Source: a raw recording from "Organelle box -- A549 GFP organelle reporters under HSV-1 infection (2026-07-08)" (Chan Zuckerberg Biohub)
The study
Live human A549 lung adenocarcinoma cells, each well carrying one GFP-tagged organelle marker, are left uninfected or given mCherry-tagged herpes simplex virus 1 (HSV-1) at MOI 3 and imaged on a spinning-disk confocal every 3 h.

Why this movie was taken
It is one of 32 infected fields (wells B1, C1) with the SEC61B marker; 18 uninfected fields (A1, D1) are controls. The collection records organelles, cell form and nuclei with and without virus; this field was not chosen for what it shows. Four panels of one field: top left, GFP-SEC61B (endoplasmic reticulum), the archive's maximum projection, which may not span the whole cell depth; top right, label-free phase reconstructed from brightfield, one plane; bottom left, viral mCherry, the infection reporter, one plane; bottom right, Hoechst (DNA), one plane. Seven frames at 0, 3, 6, 9, 12, 15 and 18 h after virus addition; 0.351 µm per pixel. Fluorescence has fixed contrast, gamma 0.7, and can saturate. Bleaching, drift and focus are uncorrected. Cells can move, divide or detach unseen between frames, and single planes can miss structures.

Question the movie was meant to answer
Over 18 h after virus addition, do the ER reporter, cell shape, nuclear DNA stain and viral mCherry change, and if so when and in which cells?

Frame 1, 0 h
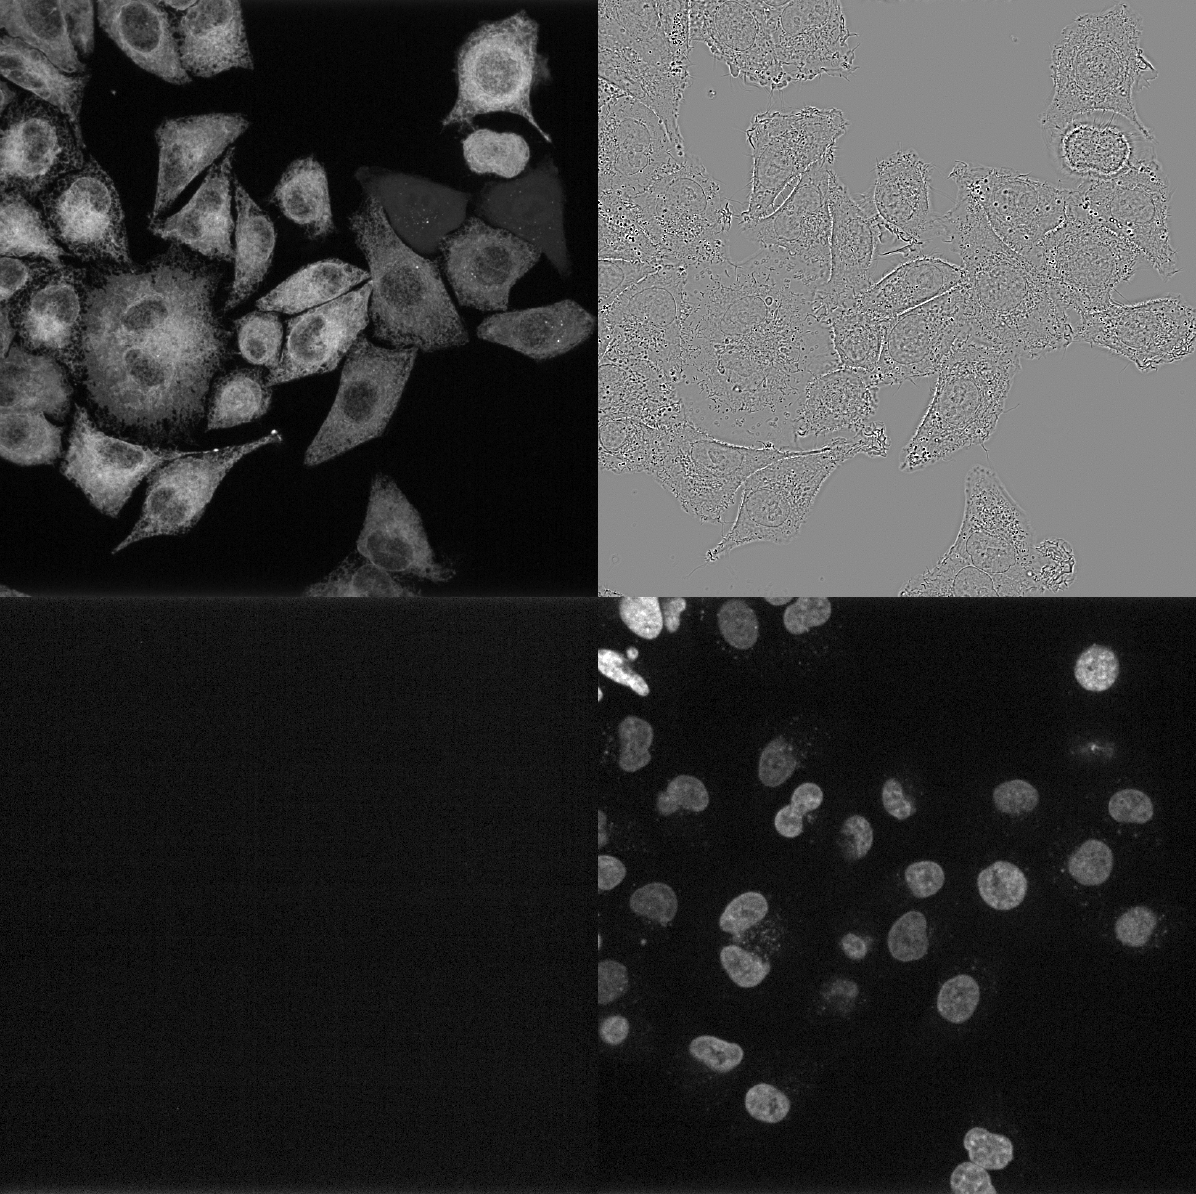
These A549 cells are flat, adherent lung epithelial tumour cells, and GFP-SEC61B, a subunit of the translocon that feeds new proteins into the ER, marks their ER. The network is dense around each nucleus and thins to a lacy mesh at the edges, clearest in a very large, spread cell with two nuclei. Reporter level varies widely, and two neighbours are nearly dark although their nuclei and outlines look ordinary, so dim GFP alone cannot be read as viral damage.

From other work, HSV-1 releases its genome into the nucleus, expresses genes in a cascade and replicates there, displacing host chromatin. Its glycoproteins are made at the ER, and capsids leave through the nuclear envelope, which is continuous with it. The experiment asks how these compartments change as viral mCherry appears.

At 0 h no cell shows mCherry above background, as expected before viral gene expression; this cannot tell which cells have taken up virus. Most cells are spread, with oval nuclei of mottled chromatin. One cell is already rounded, with only a faint streak of DNA in the Hoechst plane; it is probably in mitosis, though it could be loosening from the substrate. Rounding at this time is unlikely to be viral.

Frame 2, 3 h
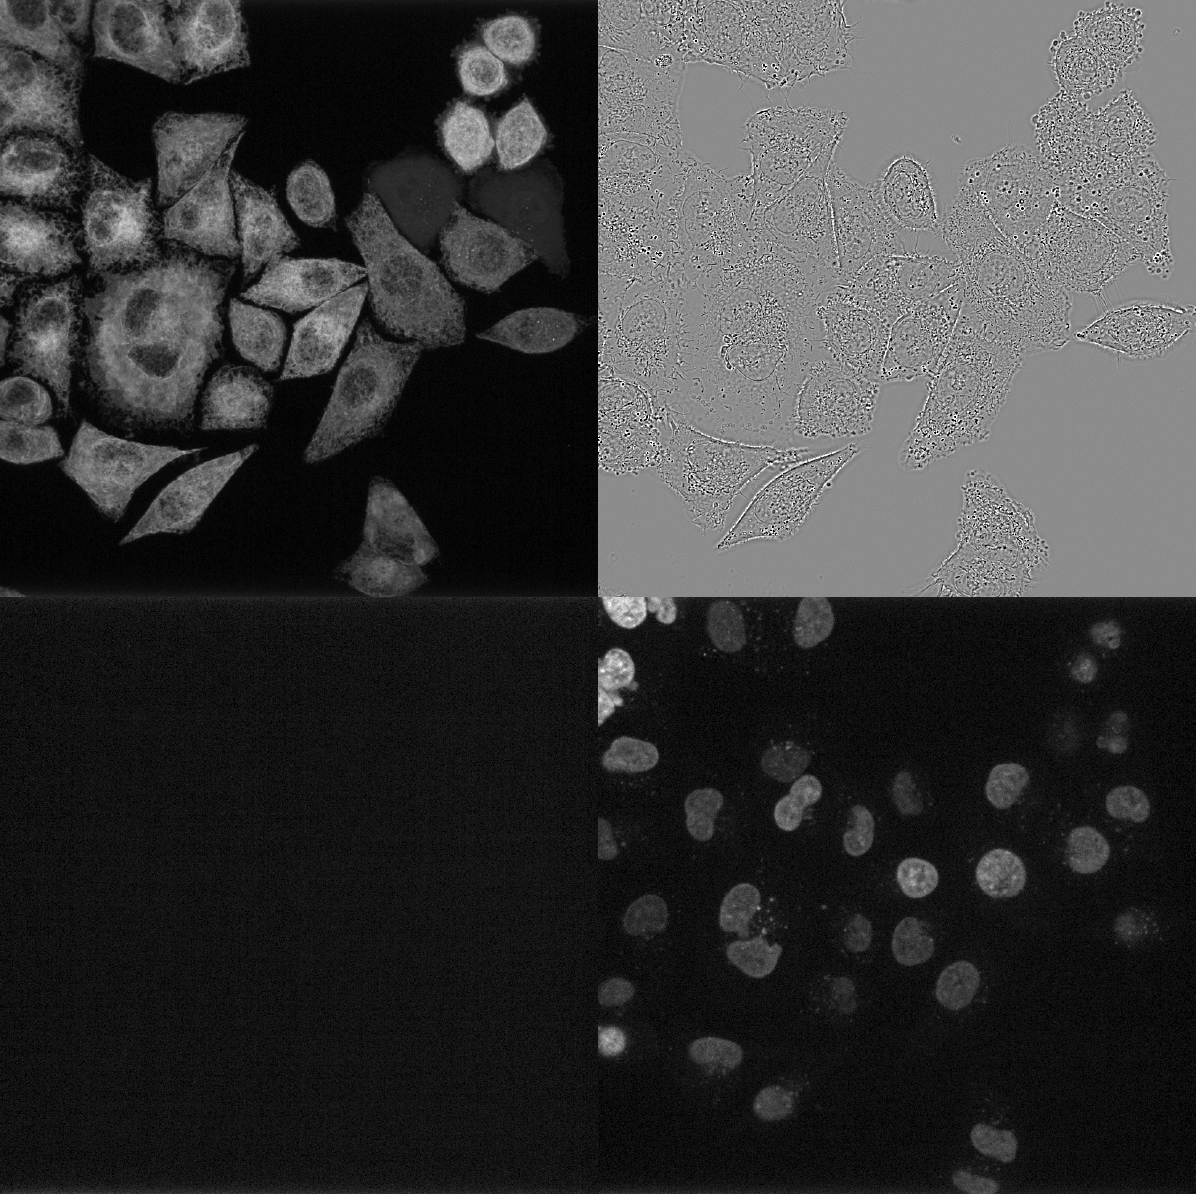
The cells are still growing and moving, with no sign yet of viral gene expression: mCherry stays at background everywhere. One cell has divided and a second probably has. The rounded cell at 0 h is replaced by two small daughters, which supports mitosis rather than detachment, and the spread cell beside it, which had a large, bright nucleus, has given way to a second pair with small, compact nuclei. Both pairs are re-forming interphase nuclei, with GFP-SEC61B packed densely around them. Adding virus has therefore not stopped these divisions, though nothing yet shows whether these cells had taken up virus.

Elsewhere, shape changes go both ways. One cell has drawn in to a smooth oval, two have become narrow spindles, one of them losing a long process, while a small cell beside the giant one has spread. The area covered by ER-marked cells is unchanged, about half of the field, so there is no general retraction; the few narrowing cells may be migrating normally or be the first to loosen. In the giant cell, the ER is denser around its two nuclei, one now notched, probably from cytoskeletal pulling or crowding. Hoechst is fainter in many nuclei, but it also fades in uninfected wells, so this is bleaching, dye or focus rather than virus.

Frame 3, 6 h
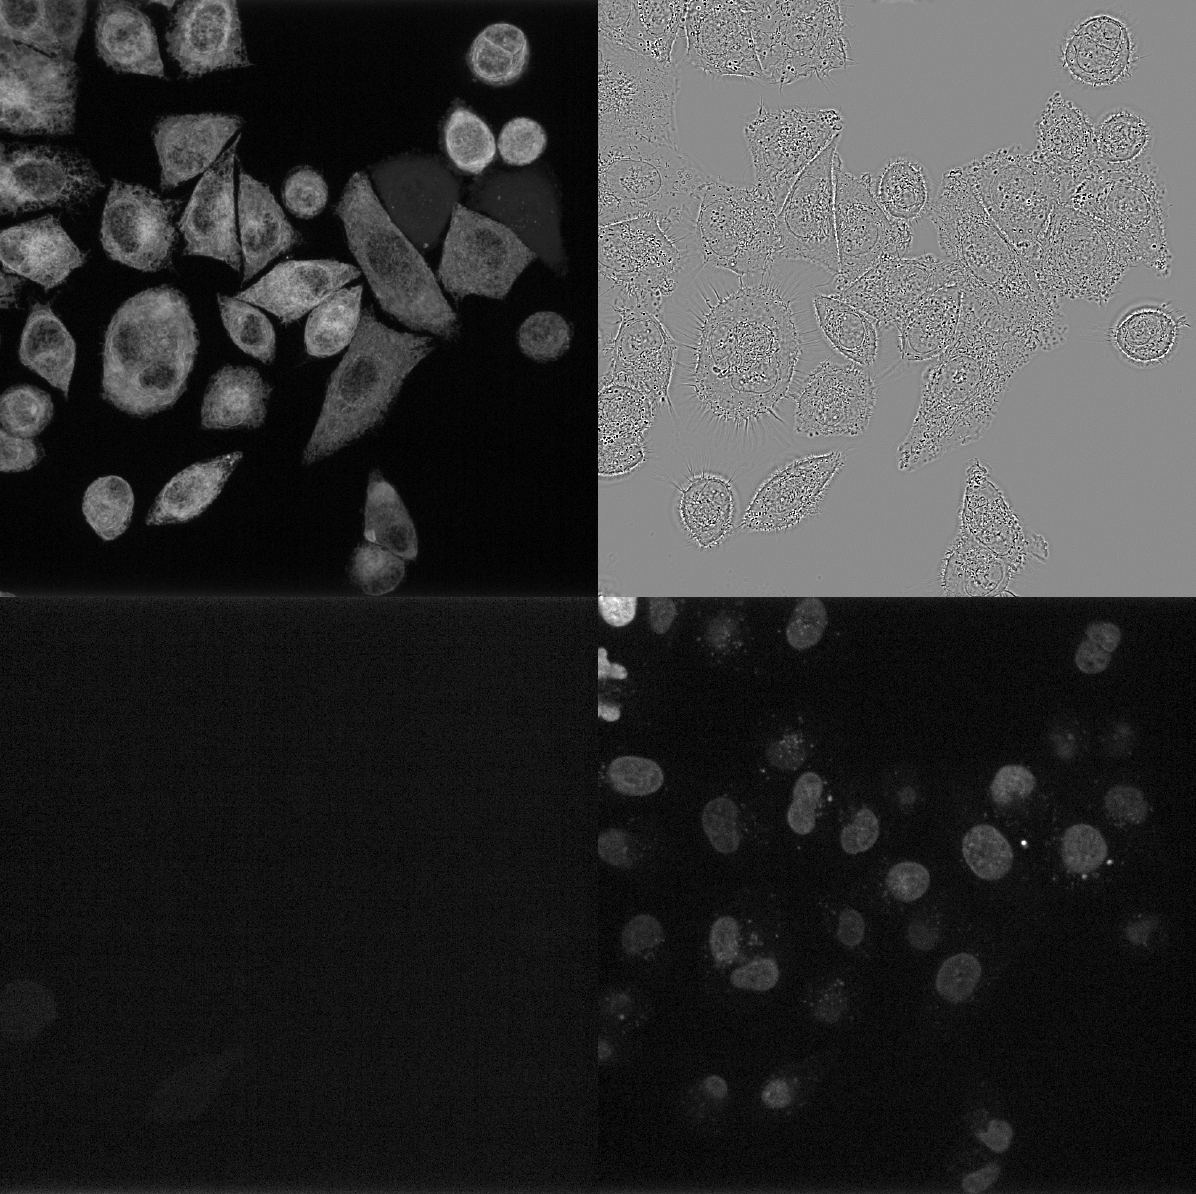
Viral gene expression is just becoming detectable, while many cells lose their spread form. Faint mCherry fills two cells: the spindle cell beside the former triangular cell, and a round cell next to the giant cell at the edge of the field. A third, the isolated round cell, is barely above background. Retraction is much wider than that: ER-marked cells cover about 41% of the field, down from 51%. The giant cell has drawn into an oval ringed by radial retraction fibres, gaps have opened between neighbours, and the triangular cell has rounded. Uninfected wells hold or gain cover over the same hours, so a general culture or imaging stress is unlikely to explain it. Adhesions and actin are probably being remodelled early in infection, before enough mCherry matures to be seen, though a response to the added inoculum rather than to viral genes is also possible.

As edges withdraw, the lacy peripheral ER packs into the cell body; this need not mean new ER. Some rounded cells show smaller or dimmer nuclei, perhaps lifted from the Hoechst plane. The upper daughter pair now shares one round outline, with ER-marked membrane between its nuclei: pressed together or fused.

The 3 h oval and one spindle have continued to draw in and are now round. Several cells, including the two GFP-dim ones, remain spread.

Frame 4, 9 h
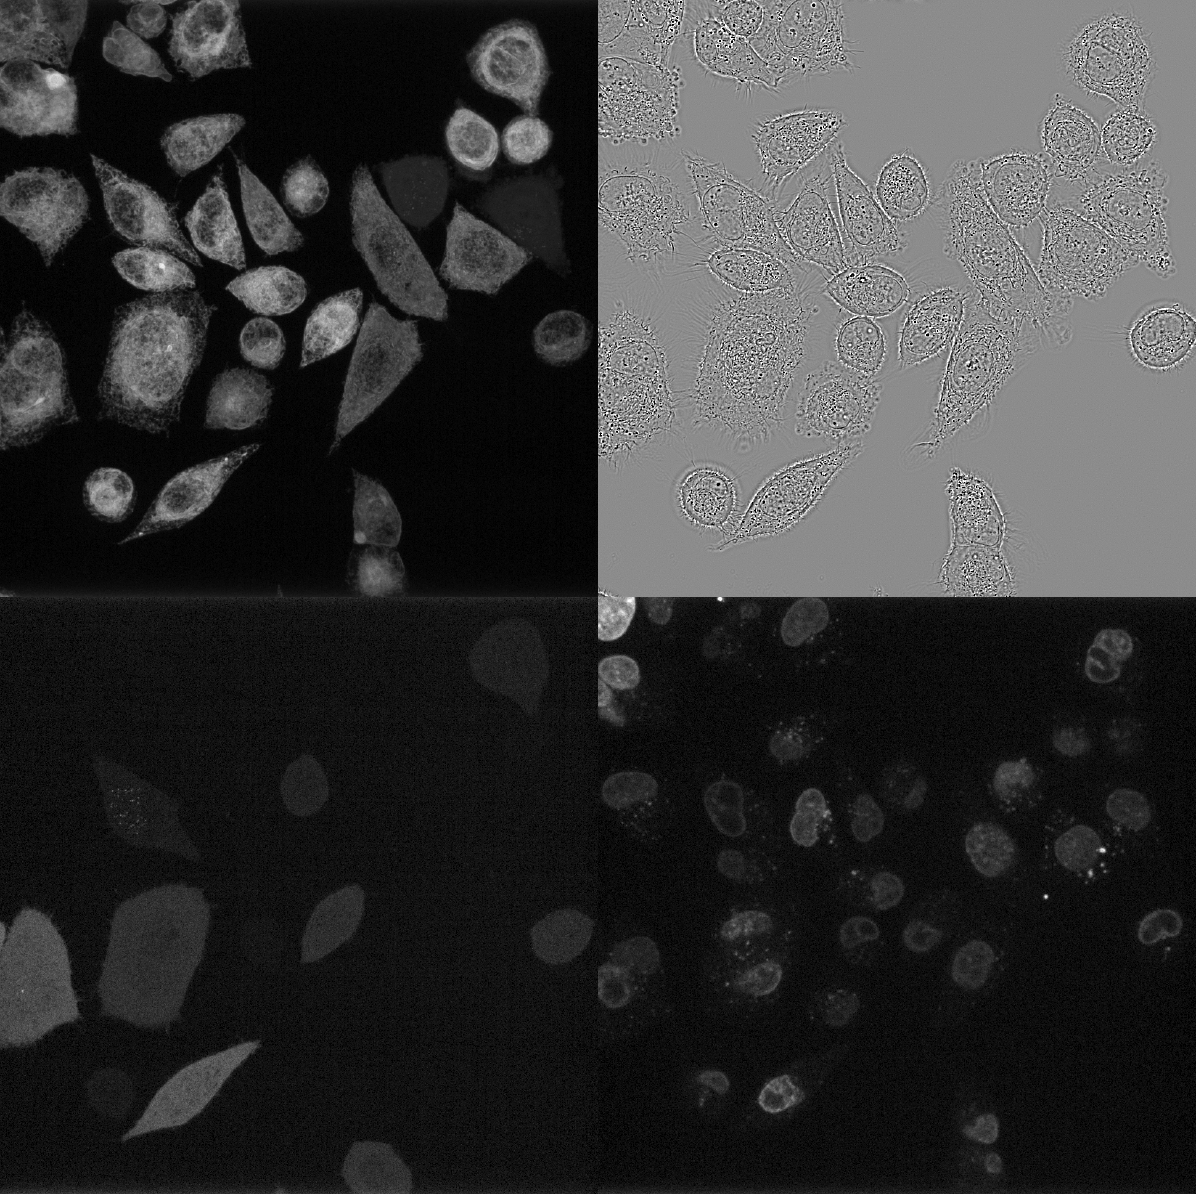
Viral gene expression has spread to about a third of the cells, and infected nuclei are being reorganised. mCherry is strongest in the spindle cell and in a large spread cell by the giant cell, and clear in the giant cell itself, the upper pair and several compact cells. About a third of the measurable nuclei now have Hoechst as a rim around a darker interior, plainest in the spindle cell, the upper pair, the isolated round cell and the elongated cell. Such rims are almost absent in uninfected wells. Expanding viral replication compartments probably push host chromatin outward, as known for HSV-1 [PMC6832731]. The elongated cell also has mCherry dots over its rimmed nucleus, possibly sites of viral assembly, depending on what the tag is fused to.

The giant cell and upper pair have re-spread, with lacy ER at the giant's edges, so the 6 h retraction was reversible, not a one-way viral effect. Other cells kept narrowing, including mCherry-negative ones. The large spread cell stands where small cells sat at 6 h, one of them already faintly mCherry-positive. Its evenly filled cytoplasm holds two unlike nuclei, one rimmed and one not: perhaps fusion of an infected cell with a neighbour, though overlap or migration is possible. The GFP-dim cells remain mCherry-negative. ER stays a continuous network, with bright foci in a few cells.

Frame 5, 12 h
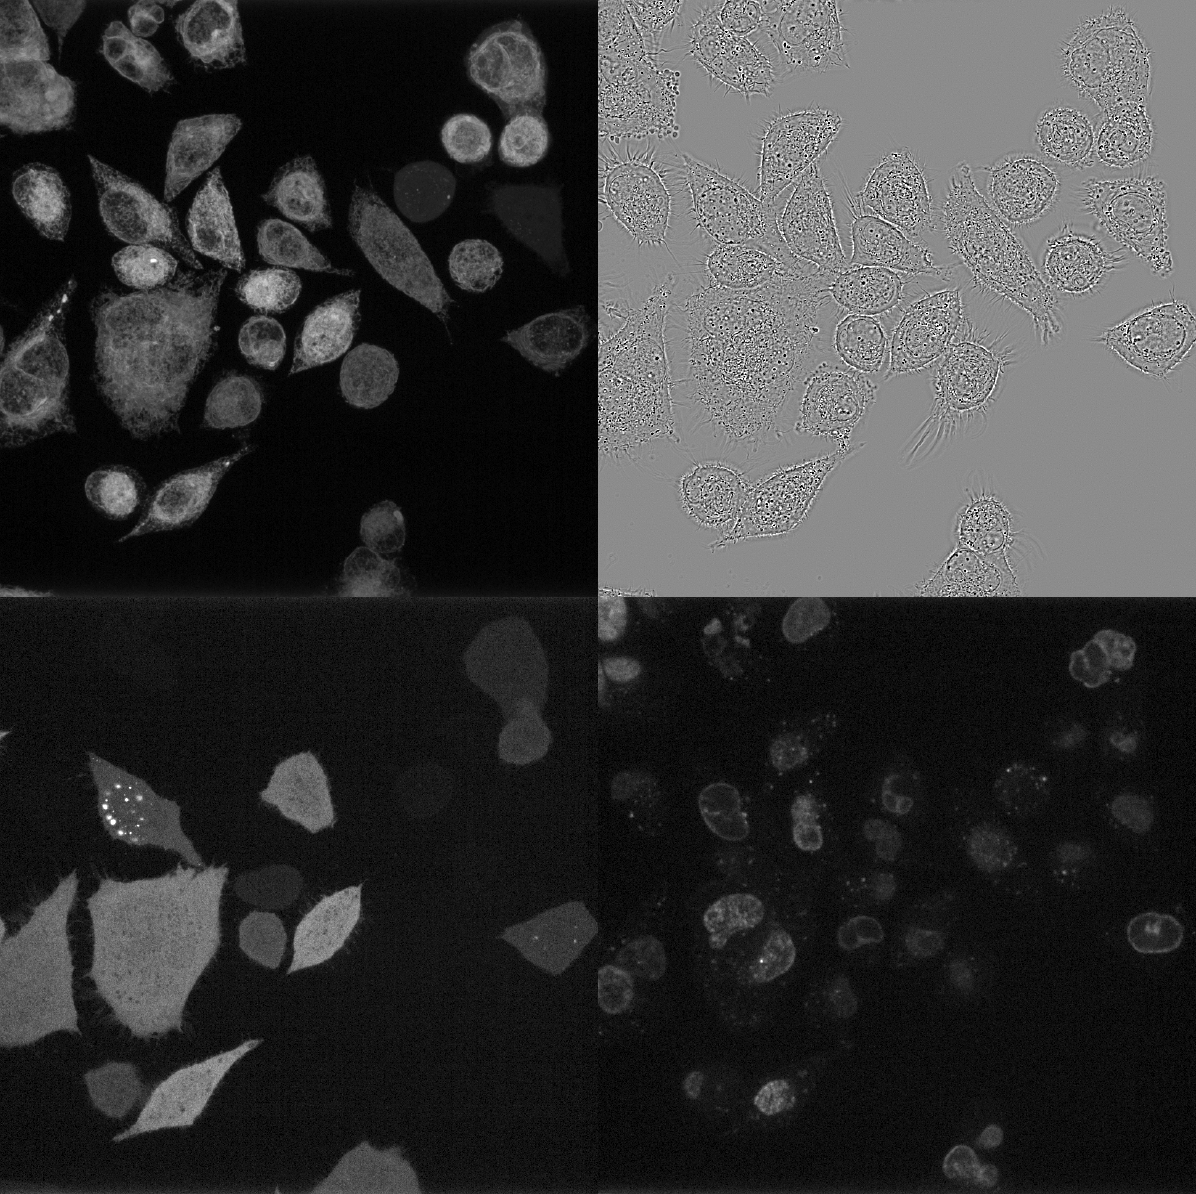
Viral gene expression is now strong in cells that were already positive, and a few more are starting. mCherry rises sharply in the giant cell, the small lens-shaped cell and the formerly round cell above them. It newly appears in a round cell touching the upper pair, and very faintly in one GFP-dim cell.

Shape follows a suggestive order. Several cells still without mCherry pull in, some leaving retraction fibres, while the giant, formerly round and isolated cells spread further as mCherry climbs. Infection may therefore pass through early retraction and then partial re-adhesion, although some positive cells stay compact.

In the elongated cell, fine mCherry dots over the nucleus have become fewer, larger, brighter bodies, perhaps by merging or continued accumulation. Its Hoechst rim and the isolated cell's, which surrounds a central clump, fit chromatin displaced by viral compartments. The lower spindle's rim now looks granular, so focus may contribute. The giant cell's ER remains continuous, spread thin to its edges.

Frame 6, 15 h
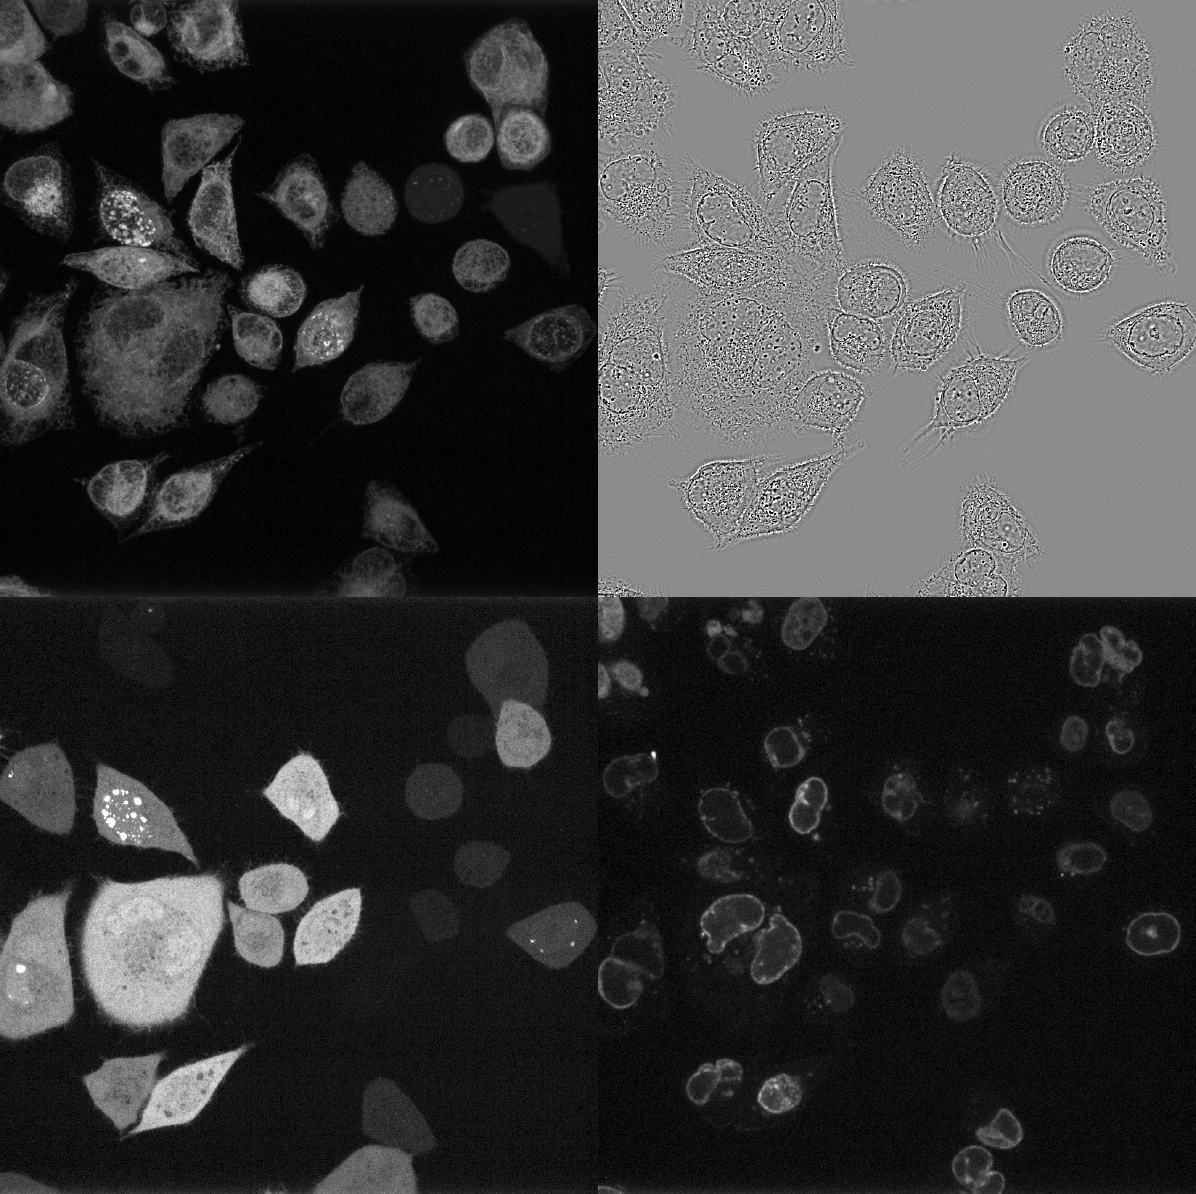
Infection is now widespread and reaches the nucleus and its membranes. mCherry climbs in the giant cell and its small neighbours and newly appears in the left-hand retracted cell and several compact ones. One GFP-dim cell is clearly positive, the other still dark.

Hoechst rims, patchy before, now mark most measurable nuclei. Both giant-cell nuclei have changed from mottled to rimmed, their combined area has grown by about a third since 12 h, and mCherry in parts of them now slightly exceeds the surrounding cytoplasm, consistent with viral compartments displacing chromatin. Nuclei also swell in other HSV-1-infected cells [PMC6832731], though flattening may contribute. Two mCherry-negative cells show strong rims as well. Uninfected nuclei at this age stay mottled, so focus alone is unlikely to explain these, and the reporter probably lags or fails there.

GFP-SEC61B gathers into bright foci over the elongated cell's nucleus, lying between its enlarged mCherry bodies rather than on them, and in the left-edge, lens-shaped and isolated cells. The lens-shaped cell has no mCherry foci at all, so bleed-through cannot explain the pattern; these may be remodelled nuclear-envelope or ER membrane. Dark, probably vacuolar, spaces open in its mCherry-filled cytoplasm.

Shape stays variable: one long mCherry-negative cell pulls in, leaving fibres, while another beside the giant cell spreads into a spindle without mCherry, weakening the 12 h link between re-adhesion and reporter onset.

